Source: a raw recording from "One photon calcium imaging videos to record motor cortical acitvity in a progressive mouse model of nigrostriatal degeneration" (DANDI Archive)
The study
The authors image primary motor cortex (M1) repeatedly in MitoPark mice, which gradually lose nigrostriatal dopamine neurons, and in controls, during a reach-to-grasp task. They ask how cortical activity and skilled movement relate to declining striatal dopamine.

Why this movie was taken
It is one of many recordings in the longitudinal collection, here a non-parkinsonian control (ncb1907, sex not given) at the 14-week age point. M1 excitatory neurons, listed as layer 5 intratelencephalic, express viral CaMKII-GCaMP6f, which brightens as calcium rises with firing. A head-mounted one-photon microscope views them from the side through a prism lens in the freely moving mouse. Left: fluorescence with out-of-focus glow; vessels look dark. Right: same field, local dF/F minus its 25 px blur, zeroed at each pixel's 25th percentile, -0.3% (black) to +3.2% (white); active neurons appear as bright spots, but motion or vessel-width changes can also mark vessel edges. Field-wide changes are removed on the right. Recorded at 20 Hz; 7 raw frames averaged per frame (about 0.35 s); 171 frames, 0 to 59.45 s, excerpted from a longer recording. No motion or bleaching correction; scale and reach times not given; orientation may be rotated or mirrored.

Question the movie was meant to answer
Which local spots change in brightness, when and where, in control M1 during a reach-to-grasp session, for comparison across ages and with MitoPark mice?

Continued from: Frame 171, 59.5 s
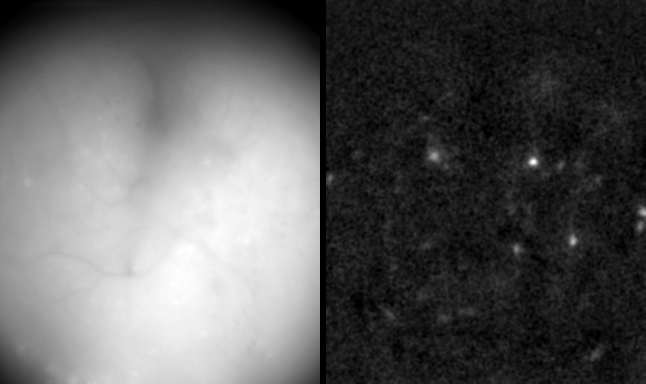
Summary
Excitatory neurons of control M1 fire in sparse, changing groups. Each burst lets calcium in through voltage-gated channels, GCaMP6f brightens, and the signal fades as calcium is cleared. Near-coincident onsets at about 2.1, 32.5 and 43.7 s suggest shared thalamic or cortical input; the group around 7.3 s assembled over about a second. Most groups then broke up cell by cell, so individual inputs, excitability or local inhibition probably set how long each neuron fired.

The neuron beside the upper vessel branches had two long episodes. The first peaked near 8.8 s and was already declining by 9.8 s. The second held two peaks, at 16.1 and 19.2 s, before tapering until about 26 s. It fired again only briefly, at 39.2 s. A far-side group led around 12.2 to 14.3 s, and the cell just above the lower vessel dominated around 33 to 35 s and 42 to 45 s. Near-quiet periods, at 4.2, 32.2 and 50.7 s, separated some groups. A far-side group peaked near 55.3 s, and other cells were being recruited by 59.5 s. Brief brain movement probably produced the strong vessel-border signals, as at 0.0, 9.8 and 37.4 s; fainter lines along the lower vessel, as at 26.9 s, appeared without measurable displacement, so vessel-width or blood-volume changes probably add to them.

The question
This movie answers the question partly. It shows which sites changed and when: the neuron beside the upper vessel branches (8.8, 16.1, 19.2 and 39.2 s), the neuron between those branches (2.1, 26.2, 33.6, 40.9, 51.1 and 57.7 s), the lateral neuron (4.5, 31.1 s), the outermost lateral neuron (2.4, 24.1, 34.3 s), the cell just above the lower vessel (2.8, 7.7, 32.9, 34.3, 42.3, 44.8 s), a second, more lateral cell above that vessel (7.3, 15.0, 18.5 s) and several far-side neurons (12.2, 13.3, 55.3, 59.1 s). Lateral, medial and midline here mean toward the edge or centre of the field, since orientation is unknown. Compact sites that stayed bright without vessel borders are the most convincing as firing. Frames at 0.0, 37.4 and 37.8 s show where movement can imitate or mask it. The local-change view saturates for the brightest cells, so their time courses must be read from raw fluorescence. Without reach times, no burst can be tied to reaching. Comparison across ages or with MitoPark mice needs those other recordings, motion correction and cells matched between sessions.

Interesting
1. Firing duration differed greatly between cells and episodes. Brief bursts halved in about 0.3 to 0.9 s, while the neuron beside the upper vessel branches took about 2.4 s to halve after 19.2 s, yet fired only briefly at 39.2 s. This could reflect persistent drive or distinct intrinsic excitability; the mixture of long and brief episodes in one cell favours changing drive. I am fairly sure of the difference, unsure of its cause. Spike inference across sessions, then patch recording of re-identified cells, would test it.

2. The group of 2.1 to 3.5 s largely returned at 32.5 to 33.9 s: nine of its ten sites rose again. This was the closest match between any two moments in the clip, but the best matches in time-shuffled data come close, so confidence is low to moderate. A separate trio, two cells by the upper vessel branches and a lateral far-side neuron, rose together near 43.7 s and dimmed together by 46.2 s, though the far-side member also fired alone at 12.2 s. Correlations over the whole session, aligned to reach video, would test recurrence; silencing thalamic input would test the source.

3. Far-side neurons fired in succession at 21.7 to 22.4 s and reversed activity between 35.0 and 36.0 s. Local inhibition or separate inputs could explain this, but neither pair was negatively correlated over the minute, so chance is at least as likely; confidence is very low. Motion-corrected cross-correlations over longer recordings, then interneuron suppression, would distinguish them.

